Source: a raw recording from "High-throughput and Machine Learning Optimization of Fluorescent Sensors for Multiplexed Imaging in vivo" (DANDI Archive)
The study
A project to optimize genetically encoded calcium indicators, asking how well they report neuronal activity in vivo. Neurons in mouse primary visual cortex expressed one green or red sensor, and several fields and depths per mouse were filmed by two-photon microscopy.

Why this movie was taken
It is one recording of many in the collection, not chosen for its content. Living mouse C01 (labelled "Control", which is not explained), imaging site 1, field 3, 160 µm deep; excitation 1100 nm. Neurons express jRGECO1a, a red sensor that brightens as calcium rises with firing. Drifting gratings were shown, but their times and directions are not in the file. Left: fluorescence in gray, fixed contrast. Right: same field, dF/F against each pixel's 25th percentile in this clip, smoothed, from -6.7% (black) to +109.2% (white); fine flickering grain is noise. The clip covers 0 to 59.6 s in 150 frames, about 0.4 s apart, each averaging 12 raw frames (30 Hz); it is an excerpt (raw frames 6750-8549 of 9640). Averaging hides faster events. No motion or bleaching correction; scale not recorded; the picture may be rotated or mirrored.

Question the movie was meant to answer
Does jRGECO1a fluorescence change in individual neurons during the visual stimulation session, and if so where, when and by how much?

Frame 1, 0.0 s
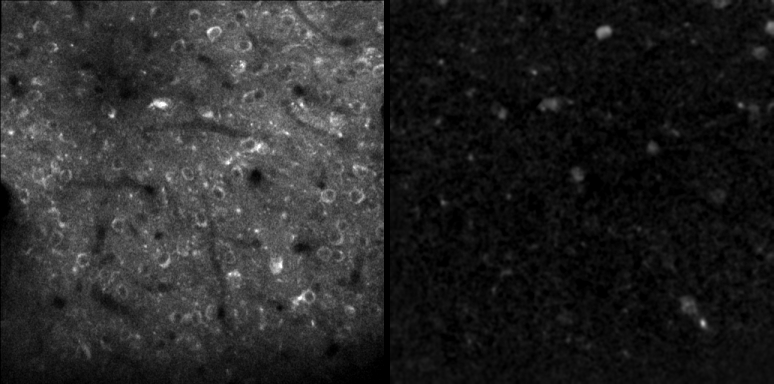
These are neurons in the superficial cortex, probably layer 2/3 at this depth, of a living mouse's primary visual cortex. Many cell bodies appear as rings because jRGECO1a fills the cytoplasm and is largely excluded from the nucleus. The finer glow between them is neuropil, the mesh of dendrites and axons, and the unlabelled blood vessels run through it as dark streaks and holes. When a neuron fires, voltage-gated channels admit calcium. Calcium binds the sensor's calmodulin domain, which brightens the red fluorophore, and the signal fades as pumps clear calcium and the sensor releases it. In mouse visual cortex, many neurons prefer particular grating directions, so the experiment probes which cells fire, when, and how strongly the sensor reports it.

At this moment activity is sparse. A handful of somata sit above their own quiet baseline, most only modestly; the strongest include a bright ring-shaped neuron near the upper edge. Small spots, such as one beside an active soma in the lower part of the field, may be dendrites or axons. Most labelled cells and the neuropil are near baseline. Resting brightness alone does not indicate firing, since it also reflects expression level. These elevations may be the tails of earlier events, and stimulus timing is unknown.

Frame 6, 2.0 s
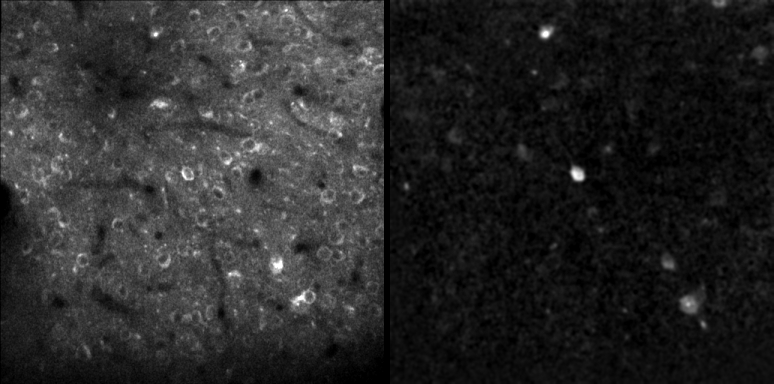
Different neurons fire at different times, so activity passes from one small set to another rather than sweeping the network. The bright ring-shaped neuron near the upper edge is nearly back to baseline within about 0.8 s, so its signal was probably the tail of an earlier event, while a soma at the top border brightens at 0.4 s and is fading by 2.0 s.

A central neuron, only modestly elevated at first, climbs from about 1.2 s to near the top of the dF/F scale. That stepwise rise suggests repeated spikes adding calcium faster than the cell clears it. A compact cell in the upper field instead jumps within one 0.4 s sample at 1.6 s, as expected from a brief burst.

Two neurons to the left of the central one rise weakly and decline. One briefly shows a faint thin process, possibly a dendrite carrying calcium from backpropagating spikes. Neuropil stays near baseline. Cell-specific timing could reflect grating preference or spontaneous firing.

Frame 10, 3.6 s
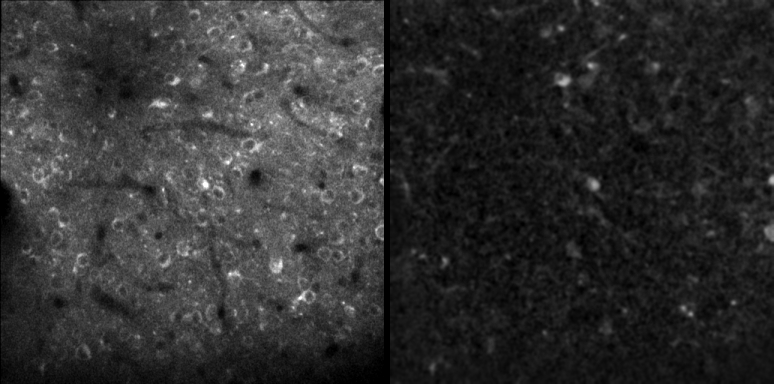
The neurons that dominated earlier are clearing calcium while others take over. The central neuron stays near its peak through 2.4 s, falls markedly by 2.8 s and is only slightly elevated by 3.2 s. This suggests that its firing slowed or stopped, letting calcium extrusion and sensor unbinding win. The compact upper-field cell dims by 2.4 s, and the active soma low in the field fades more gradually.

Another upper-field neuron brightens within one sample at 2.4 s, together with a process leaving its soma. This is probably a dendrite invaded by backpropagating spikes. It then decays over roughly a second. A soma beside the central neuron is bright at 3.6 s; both were faintly visible separately at 3.2 s, so this is probably a second cell.

From 2.8 s the neuropil itself brightens across the whole field, by about 4% in 1.2 s, and faint dendrites and axons emerge. Several somata join, including another upper-field cell and two at the side border. The tissue does not shift sideways, and the rise scales with tissue brightness, so this is probably a surge of shared input. In mouse V1 gratings drive neuropil strongly and reliably [PMC5519560], so a grating may have begun here.

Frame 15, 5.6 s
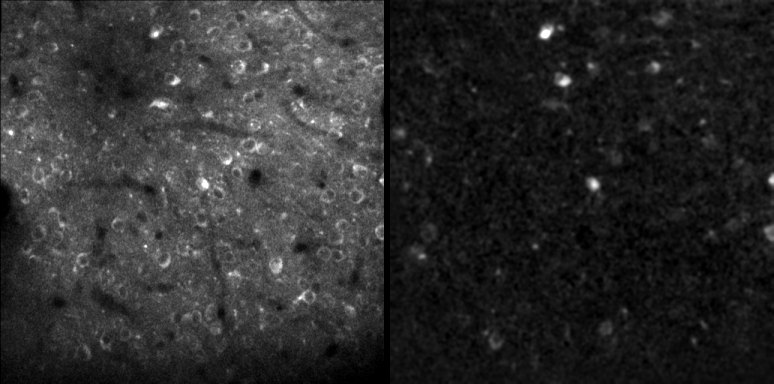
Several neurons now hold high calcium together, rather than flashing briefly one after another. The soma beside the earlier central neuron, already bright at 3.6 s, climbs to near the top of the dF/F scale by 4.4 s and is only slightly dimmer at 5.6 s. A plateau this long suggests sustained or repeated firing, since pumps and sensor unbinding would otherwise bring it down. Thin processes below it, clearest around 4.4 s, are probably its dendrites.

Two upper-field neurons are also persistently active: one dips at 5.2 s and partly recovers, perhaps with renewed firing, while the other builds to about 86% at 4.8 s and declines by 5.6 s. A neuron beneath the first jumps at 4.4 s and then fades. Near the upper edge, the compact cell that fired at 1.6 s fires again, jumping from about 33% to 97% by 4.8 s and staying there. The two side-border cells also hold at roughly 35 to 65%, with no tissue shift to explain it, so they too are probably firing.

Neuropil stays about 2 to 4% raised throughout, so the overlapping activity with staggered onsets probably reflects shared input, such as one grating exciting cells with similar preferences; spontaneous firing remains possible.

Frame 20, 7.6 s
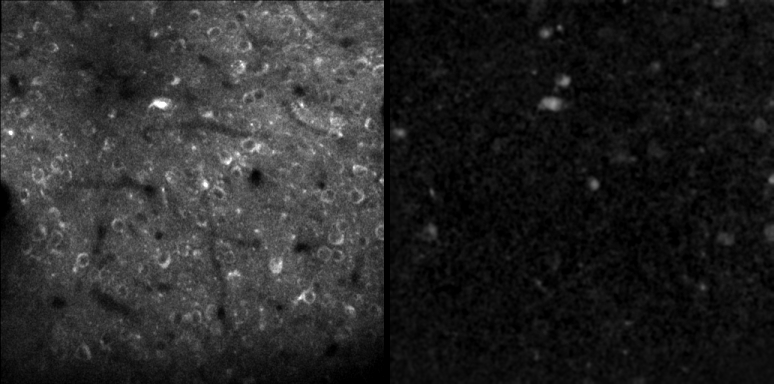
Calcium now fills much of one neuron's dendritic arbor as well as its soma. The neuron beneath the two active upper-field cells, nearly quiet at 6.0 s, jumps within one sample at 6.4 s, with thin processes radiating from it. A burst whose spikes backpropagate into the dendrites probably caused this. The processes fade by 6.8 s and are largely gone by 7.2 s, while the soma stays high. Thin dendrites generally clear calcium faster because they have more membrane per volume, although their weaker signal also sinks into noise sooner.

Its upper neighbour brightens again by 6.8 s, probably from renewed firing. A ring-shaped neuron near the left border also peaks then, as does a separate set of branching processes nearby whose parent cell is uncertain.

From 6.8 to 7.6 s, the soma of the long central plateau and several others decline together, and the neuropil falls back to baseline with them, about 4 s after it rose. The central soma loses half its signal in 0.4 to 0.8 s, near the 0.39 s half-decay reported for jRGECO1a when a grating ends [PMC4846379]. Shared drive has probably stopped, as at the end of a grating: that study used 4 s gratings.

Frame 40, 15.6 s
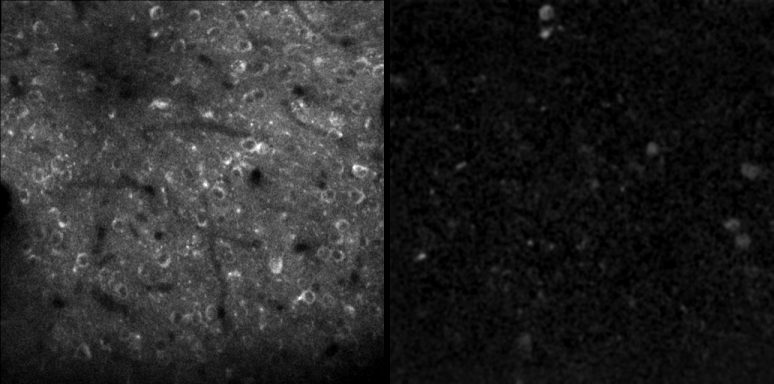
Activity ebbs and then returns through a partly different set of neurons. By 8.8 s nearly all the previously active cells are close to baseline. Neuropil rises again from about 10.8 s, 8 s after its previous rise, and subsides after about 14.0 s. Repetition at this spacing suggests successive gratings; 4 s gratings separated by 4 s blanks were used with this sensor before [PMC4846379]. The central soma of the earlier plateau takes part again, climbing from near baseline at 10.8 s to above 80% at 12.4 to 13.2 s, so it had gone quiet rather than left the focal plane.

The strongest response comes from a neuron near the right border. It starts at 10.8 s, and by 11.2 s its soma is at the top of the dF/F scale with several dendrites lit, probably from an intense burst with backpropagating spikes. By 12.8 s the dendrites have faded while the soma stays raised, and it climbs again to about 94% near 14 s, which points to further spikes.

Another soma is high from 12.0 to 14.0 s. At 14.4 s two upper-edge neurons are bright together, one being the compact cell that fired twice before. By 15.6 s all are dimming, as clearance outpaces calcium entry.

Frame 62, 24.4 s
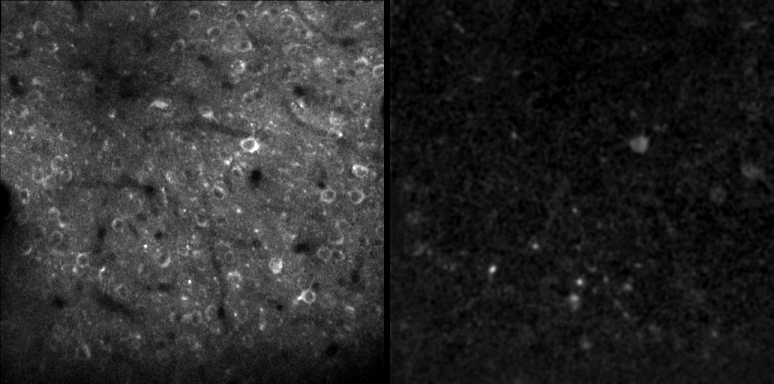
The population goes quiet, then recruits another small set of neurons, some of them already active earlier. One soma near the upper-left corner begins to rise at 16.8 s, is close to the top of the dF/F scale at 18.4 s and down to about 20% by 20.0 s, as expected if a strong burst stopped and calcium was cleared. Neuropil rises again more gradually, by a few per cent, around 19 to 21 s, roughly 8 s after its last rise. At 20.4 s branching processes light up briefly in the lower-left part of the field, probably the dendrites of a neuron whose soma is out of the plane or silent.

By 21.6 s, two well-separated neurons right of centre are active together at about 55 to 65%. The first is the soma that was high from 12.0 to 14.0 s, and the second had risen moderately near 14 s; both were quiet in between, so this is renewed firing, perhaps to gratings they both respond to. Both dip at 22.4 s, recover slightly at 22.8 s and have faded by 24.4 s, when the ring-shaped neuron directly beside the first is rising instead. Neighbours can prefer different directions, which would explain such a handover. The small bright spots low in the field are probably dendrite or axon segments, with uncertain parent cells.

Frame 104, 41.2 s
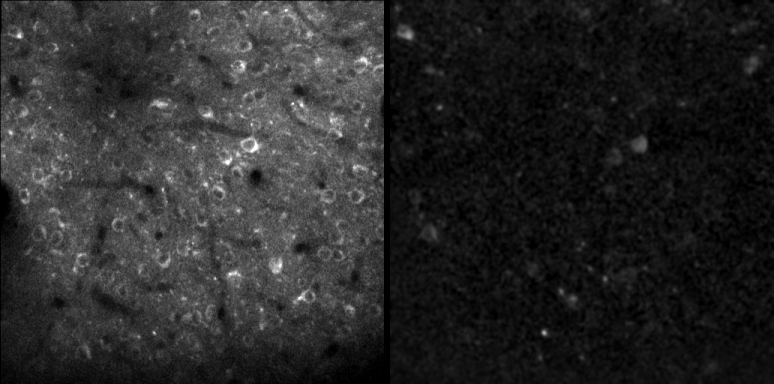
The local circuit goes through its broadest activation so far, then falls quiet and recruits other cells. After the ring-shaped neuron peaks at 24.8 s and fades, neuropil climbs from about 26.8 s to roughly 8% above baseline at 28.8 s. Around 28.4 to 29.2 s about twenty sites are active at once, including a neuron near the left border that stays high from 27.2 to 30.4 s, one below centre, two in the upper field and the upper-left soma of 18.4 s. By 32.4 s almost all are quiet. Many cells rising and falling together over about 4 s suggests a common drive, perhaps a grating this group responds to, though a change in brain state could add.

Neuropil rises again from 34.8 s, with a different set. A neuron near the upper right border reaches 75% at 35.6 s, falls within 1.6 s, and fires again at 37.6 and 38.8 s. A soma low in the field is raised at 37.2 to 37.6 s, dips, and brightens again at 39.2 s. The ring-shaped neuron is near baseline at 38.4 s, at the top of the scale at 39.6 s with thin dendrite-like processes, and clearly dimmer by 41.2 s, probably an intense burst with backpropagating spikes and then clearance. Two of its neighbours fired earlier, at 35.6 and 37.6 s, consistent with the mixed preferences known in mouse visual cortex.

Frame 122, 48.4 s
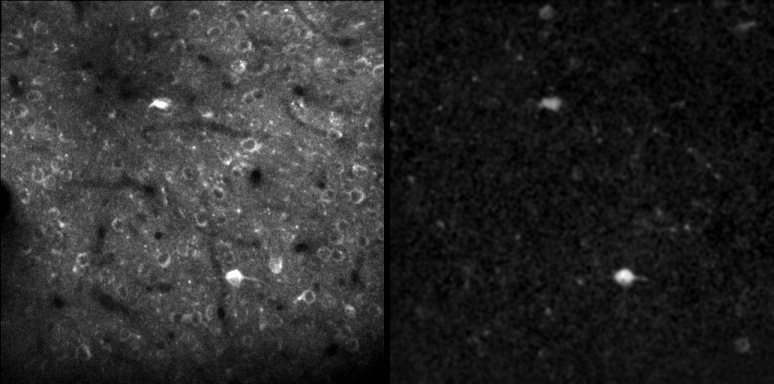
Two widely separated neurons fire almost together, and calcium lights up much of their dendritic trees. Both are near baseline at 46.0 s and rising at 46.4 s. At 46.8 s their somata reach the top of the dF/F scale, so their true peaks are unknown, and dendrites light up on both, most widely around the lower cell, which is the low-field soma that fired at 37 to 39 s. Bursts that backpropagate and open dendritic calcium channels probably caused this, though local synaptic or dendritic events could add calcium. Tissue movement is unlikely, as neighbouring cells do not change similarly. By 48.0 to 48.4 s most branches have faded, leaving a short stub on the lower cell, while both somata remain raised, again consistent with faster dendritic clearance. The coincidence could reflect shared drive or chance.

Before this, neuropil rises again at 42.8 s, and the neuron near the right border that burst at 11.2 s starts with it, its dendrites lit. It is at the top of the scale by 43.2 s, then declines over several seconds with a partial rebound at 46.4 s. Firing in step with two separate neuropil rises makes a repeated stimulus a likely driver of this cell. An upper-edge neuron stays bright from 44.8 to 47.2 s, suggesting repeated firing, and is much dimmer by 48.4 s.

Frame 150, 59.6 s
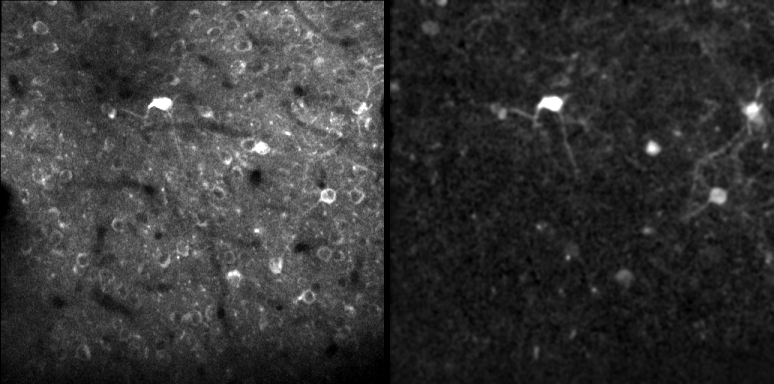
The two neurons that burst together near 47 s now fire at separate times, so their earlier coincidence looks more like chance or only partly shared drive. As neuropil rises at 50.8 s, a right-border neuron jumps to the top of the dF/F scale within one sample, with processes lit beside it, and fades by about 53 s. The upper cell follows at 51.6 s and stays at the ceiling to 54.0 s, its dendrites lit until about 52.8 s; its soma has fallen to about half scale by 56.0 s. A neuron below the first right-border cell is high from 52.0 to 54.8 s. The lower cell starts at 55.6 s and lights its soma and a wide arbor at 56.0 s. Fine branches dim first, while one thicker proximal dendrite persists to 57.6 s, as expected if backpropagating spikes load the whole tree and thin branches clear calcium faster.

The upper one bursts again at 57.6 to 58.0 s, while the lower is still bright, and stays at the ceiling to 59.6 s. At 58.8 s the neuropil jumps from about 5% to 9% across the field, its largest value, and about twenty sites are active. Among them is the compact soma active near 13 and 22 s; a neuron near the right border and another below it peak by 59.6 s, with dendrites between them. This onset comes 8 s after the one at 50.8 s, so a new grating is a likely trigger, though the upper cell had already begun firing.

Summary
When these visual cortex neurons spike, calcium enters and brightens jRGECO1a; the signal fades as pumps and buffers lower calcium and the sensor releases it. Activity passed among small, overlapping groups of neurons on top of a shared rhythm. Neuropil rose by a few per cent about every 8 s, near 2.8, 10.8, 18.8, 26.8, 34.8, 42.8, 50.8 and 58.8 s, and on average about twice as many sites were active in the 4 s after each onset as in the following gap. Several cells held high calcium from about 4 to 7 s and fell together near 7 s. New groups followed: a right-border neuron with lit dendrites at 11.2 s (active again at 43 s), two cells right of centre at 21.6 s, and a ring-shaped neuron at 24.8 and 39.6 s. The broadest activations, about twenty sites, came near 28.8 s and from 58.8 s. Two distant neurons burst together at 46.8 s, then mostly separately from 51.6 s, with calcium filling their dendrites, probably through backpropagating spikes.

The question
Yes, jRGECO1a fluorescence changes in individual neurons, in scattered somata and some dendrites, starting within one or a few 0.4 s samples and usually fading over one to several seconds. Many rises are modest; the strongest reach or exceed the +109% display limit, so their peaks are unknown. No sideways tissue shift explains them. The 8 s rhythm fits the 4 s grating, 4 s blank cycle used earlier with this sensor [PMC4846379], and gratings drive neuropil reliably in mouse V1 [PMC5519560], so gratings probably set it. A jRCaMP1b recording from another mouse shows the same period, but two other fields of this mouse do not show it clearly. Some bursts, as at 18.4, 24.8 and 56.0 s, fall between the neuropil rises. Stimulus times and directions are still needed to prove the cause and establish tuning.

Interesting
First, the upper neuron is active near 4.4 and 6.4 s, stays near baseline from roughly 13 to 42 s, then bursts repeatedly from about 46 s, not simply once per 8 s cycle. This could reflect direction preference, arousal or, less likely, a slow focus change. Aligning it with stimulus, running and pupil records would separate these.

Second, thin dendrites go dark before their somata after bursts at 6.4, 11.2, 46.8 and 56.0 s. Faster clearance from thin branches is likely, but weaker signal and the soma's clipped display exaggerate it. Faster imaging with matched signal-to-noise, or simultaneous patch recording, would test this and reveal any local dendritic events.

Third, the upper neuron's soma looks filled rather than ring-shaped even when quiet, as at 15.6 s. Nuclear filling accompanies altered responses with GCaMP, but was not seen with jRGECO1a even after more than 130 days of expression [PMC4846379], so the plane more probably grazes the cell's edge. A z-stack and a nuclear marker would decide.

